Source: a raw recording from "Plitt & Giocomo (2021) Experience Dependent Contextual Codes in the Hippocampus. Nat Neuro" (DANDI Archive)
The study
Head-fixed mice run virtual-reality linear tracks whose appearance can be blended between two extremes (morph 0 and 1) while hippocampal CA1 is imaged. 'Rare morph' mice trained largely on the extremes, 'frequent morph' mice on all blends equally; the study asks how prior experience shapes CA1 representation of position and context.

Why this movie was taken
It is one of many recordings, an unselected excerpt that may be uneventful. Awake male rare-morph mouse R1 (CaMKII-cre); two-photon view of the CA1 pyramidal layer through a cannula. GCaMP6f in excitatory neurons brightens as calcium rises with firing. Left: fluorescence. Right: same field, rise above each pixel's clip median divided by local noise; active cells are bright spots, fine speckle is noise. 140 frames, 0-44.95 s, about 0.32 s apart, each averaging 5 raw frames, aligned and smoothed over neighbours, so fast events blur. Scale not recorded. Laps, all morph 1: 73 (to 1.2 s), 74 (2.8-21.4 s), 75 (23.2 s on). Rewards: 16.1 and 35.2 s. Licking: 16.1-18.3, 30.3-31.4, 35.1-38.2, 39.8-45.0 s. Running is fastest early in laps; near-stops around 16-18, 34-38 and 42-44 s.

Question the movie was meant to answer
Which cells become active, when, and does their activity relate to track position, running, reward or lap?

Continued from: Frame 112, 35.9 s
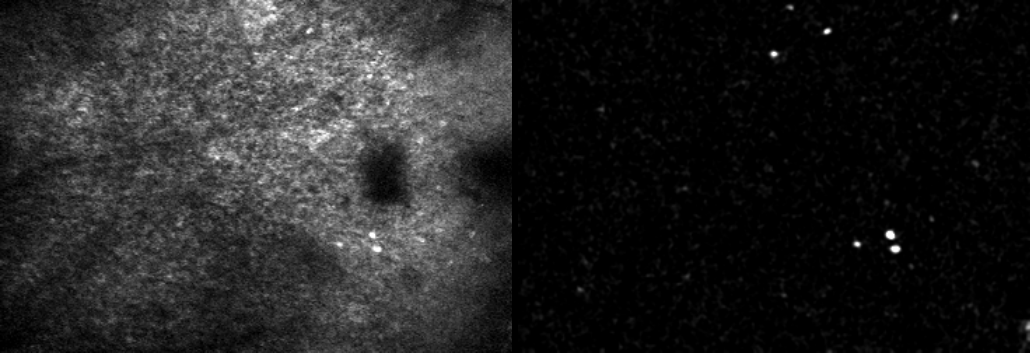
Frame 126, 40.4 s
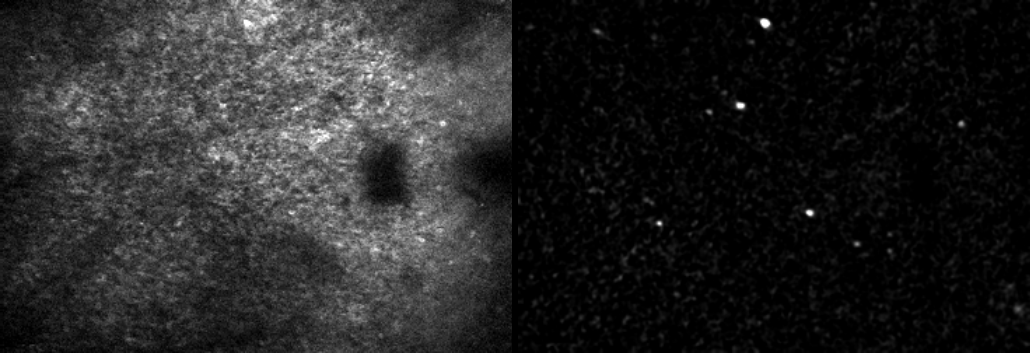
CA1 keeps one tight cell cluster active through the reward stop, its members bursting again at different times, then returns to a scattered relay as the mouse moves off. By 37.5 s almost everything but the adjacent pair below the gap is silent, including the upper-field cells that rose after reward.

The pair does not behave as one. The first partner dims near 37.2 s while the other stays bright, then recovers by 37.8 s and holds to 38.8 s, after licking ends; the other is almost gone by 38.2 s. Their neighbour, faint at 37.5 s, is strong again at 38.2-38.8 s, one of the upper-field cells re-brightens with it, and a cell beside them is strong only near 38.2 s. These rebounds at one place, about 360 cm, show that calcium was renewed by fresh bursts rather than slowly cleared.

All the cluster is off by 39.8 s, when the mouse has advanced only a few centimetres. Licking resumes at 39.8 s, yet the cluster is only faint at 40.4 s, so licking alone does not drive it strongly; stopping place, immobility or consumption remain possible. New cells take over beyond the gap and in the upper field, where one hands over to its neighbour by 40.4 s.

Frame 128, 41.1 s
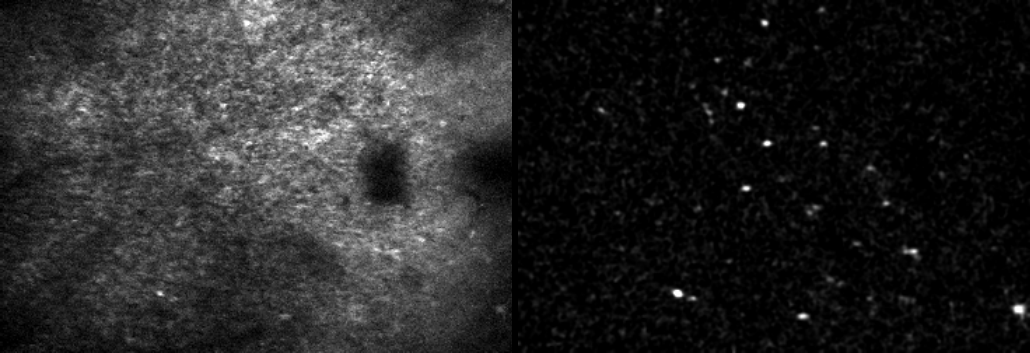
CA1 widens its active set as the mouse moves on from the reward stop, going from a handful of cells to about a dozen within 0.7 s. The mid-field neuron strong at 40.4 s dims at 40.7 s and is nearly gone by 41.1 s, and the upper-margin cell weakens more slowly. One upper-field neuron stays bright throughout, probably through continued bursting.

Recruitment is staggered. A cell at the far lower edge, already faint at 40.4 s, climbs steadily. A lower-field neuron is dim at 40.7 s and bright even in raw fluorescence by 41.1 s, while its close neighbour stays dim. Others in the upper and middle field and below the gap become clear mainly at 41.1 s. Slight tissue movement could add some of the faintest spots.

Licking has continued since 39.8 s, so licking alone does not explain this turnover. Scattered cells also came on after lap 74's stop; late-track place fields would fit, but changing speed before the next near-stop at about 42 s could also recruit them.

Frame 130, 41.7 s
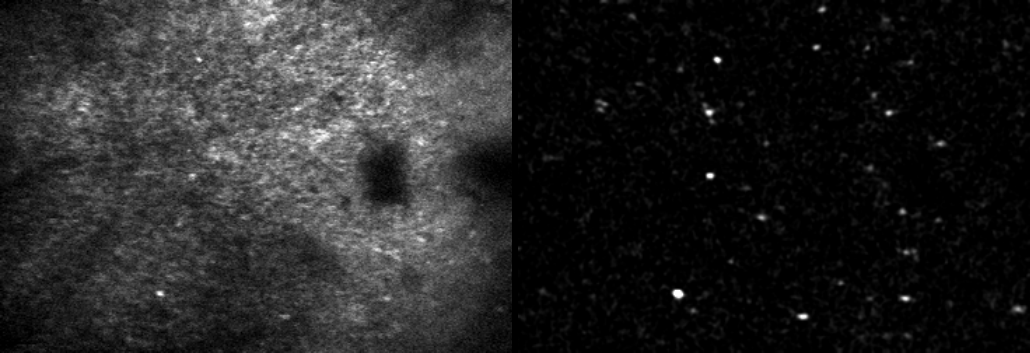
CA1 swaps most of its upper- and mid-field active cells within 0.6 s, while a few lower-field neurons keep going. The upper-margin cell is gone by 41.4 s. One strong upper-field neuron falls to dim at 41.4 s and is gone by 41.7 s. Another, along with the mid-field neuron, holds to 41.4 s before both collapse, so their firing probably stopped slightly later.

Replacements are equally staggered. An upper-field neuron goes from faint to bright even in raw fluorescence by 41.4 s, while a second upper cell and a mid-field cell are strong only at 41.7 s. The first and the mid-field cell occupy spots already active earlier in both laps, near the start and about a quarter to half way along. If they are the same neurons, each fires at more than one place, or also follows running speed. The brightest lower-field neuron persists, probably through repeated bursts. A cell farther toward the vessel side joins by 41.4 s, as the one at the far lower edge fades.

Licking continues unchanged, so it cannot by itself explain this handover. With a near-stop due at about 42 s, the layer has not yet thinned as it did before the second reward; successive late-track place fields fit, but slowing or elapsed time could also shift the active set.

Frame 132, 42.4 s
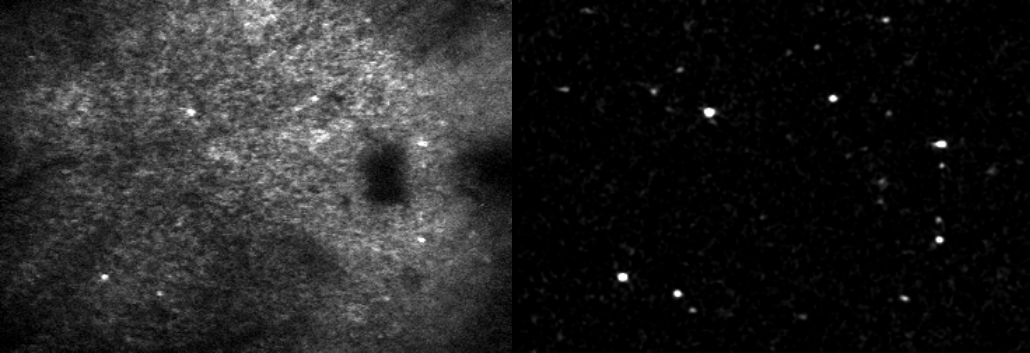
CA1 condenses into a smaller set of strongly active cells as the mouse reaches its near-stop. The upper-field neuron that came on at 41.4 s and the mid-field one of 41.7 s dim at 42.0 s and are gone by 42.4 s, so their bursts were brief. The persistent lower-field neuron finally begins to weaken at 42.4 s, probably as its firing slows.

The replacements are few but intense. An upper-field neuron and one beyond the gap's far edge, both already active at 41.7 s, become bright by 42.0 s and hold. A lower-field neuron appears at 42.0 s and strengthens, while one below the gap and another in the upper field become strong only at 42.4 s, several of them standing out even in raw fluorescence. The cell below the gap lies in the spot of the one that stayed strong at 13.3-14.2 s in lap 74, when the mouse was walking at about 340-350 cm. It is now near 425 cm, so a single fixed place field does not explain it.

The dimmer scattered activity thins, but many more cells remain visible than the one to three left during each reward stop, so halting has not silenced the layer. The strong newcomers could code this place, slowing, or continued licking, although licking began over 2 s earlier.

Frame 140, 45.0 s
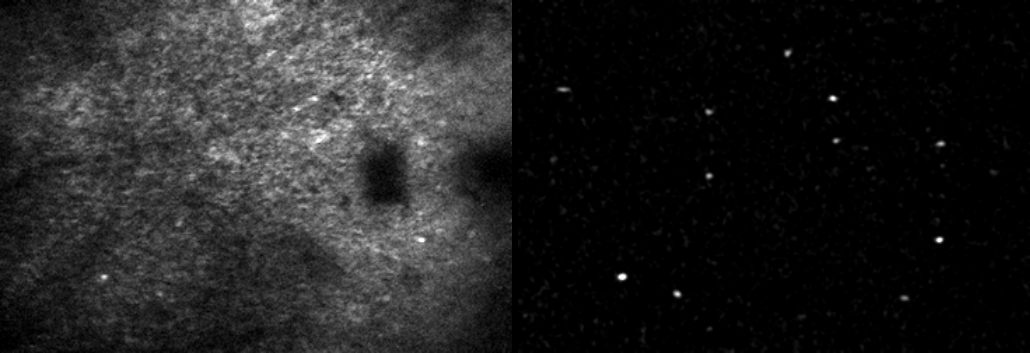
CA1 nearly stops its relay while the mouse is almost stationary, keeping much the same small set of neurons active for over two seconds. Two lower-field neurons, one below the gap and one in the upper field last from 42.4 to 45.0 s. GCaMP6f would probably have decayed over that time without further spikes, so they are likely bursting repeatedly. The cell below the gap dips at 43.3-43.7 s and recovers by 44.0 s, which supports renewed firing.

Change is slow. The brightest upper-field neuron fades gradually and is dim by 44.6 s, while the cell beyond the gap's far edge weakens. Another upper-field neuron peaks near 43.3 s, a mid-field one joins at 44.0 s, and another appears at 44.6 s.

While the mouse ran fast, the active set was replaced within about a second; here it hardly changes in two. That weakens elapsed time as the sole driver and favours position. None of the strong cells of either reward stop takes part, so these neurons do not signal halting or licking in general. The layer is also less quiet than at those stops, with about a dozen cells still on. Place near 425 cm, or a combination of place and state, fits best, but this stop happens only once.

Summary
CA1 excitatory neurons took turns in sparse bursts, reported by GCaMP6f as calcium rose and cleared. Usually only a handful to a dozen or so scattered cells were strongly active. The sequence was not random: many cells active as lap 74 began came back in similar order about a lap later. The relay ran on between laps (1.3-2.3 s and 22.0-23.3 s), with some of the same cells both times. Activity thinned in mid-lap (about 7-12 s and 28-29 s). Near the first reward it widened at 15.2 s, at least six more cells flashed at 16.2-16.8 s, then the layer fell almost silent except for one lower-field neuron, bright to 18.1 s. It stayed quiet until the mouse set off at about 20 s. At the second reward a different cluster, below the gap, stayed active from about 35 to 38.8 s. At the unrewarded near-stop from 42.4 to 45.0 s a third set persisted, with about a dozen cells still on.

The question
Largely for lap stage, partly for what drives it. Of 65 spots strong between 0.6 and 6.5 s, 35 lit again 19.5-22.5 s later, one lap on; at other delays at most 4 did. Examples are the lower-field between-lap cell (2.5 and 22.6 s), upper cells at the lap's start (3.2 and 23.6 s), the bright upper cell (4.8 and 25.8 s) and a mid-field cell at about 305-330 cm (11.5 and 31.7 s). Another clip from this mouse, between two morph 0 laps, shows the same kind of repeat. Identity rests on location, but residual sideways drift is negligible. Successive place fields fit best. The two laps had similar speed profiles, so time since lap start and running are not fully separated from position. Reward, stopping or licking in general do not explain the persistent stop cells: the lap 74 neuron rose before reward, only flickered at the second one, and faded while the mouse was still in place. All laps shown are morph 1, so context cannot be judged.

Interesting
1. Turnover followed running. The active set lost its resemblance to itself within about 1 s at 60-75 cm/s, about 2 s at 13-16 cm/s, and kept much of it beyond 2 s at each stop. Position may pace the sequence more than time does. Moderate confidence; compare population similarity against distance and time over many laps, and decouple the visual scene from running.

2. Each stop held different cells. Of 20 strong around the first reward stop, 3 were active around the second, and none at the unrewarded stop. The halts were at about 383, 361 and 424 cm, so place, or place combined with reward, may select them. In other work some CA1 cells keep a fixed position relative to reward when it moves (PMC12229899); the persistent first-stop cell here does not clearly do so. Low to moderate confidence; compare many stops at matched places with and without reward.

3. One cell lit up with its branches at 27.2 s and again at 28.5 s, and a thin process glowed at 33.0 s. Strong bursts or dendritic spikes could be spreading calcium; bursts driven by dendritic plateaus are one proposed route to new place fields (PMC12483510). Moderate confidence in calcium within processes, low in the cause; image sparsely labelled somata and dendrites faster, and check whether a field appears on later laps.

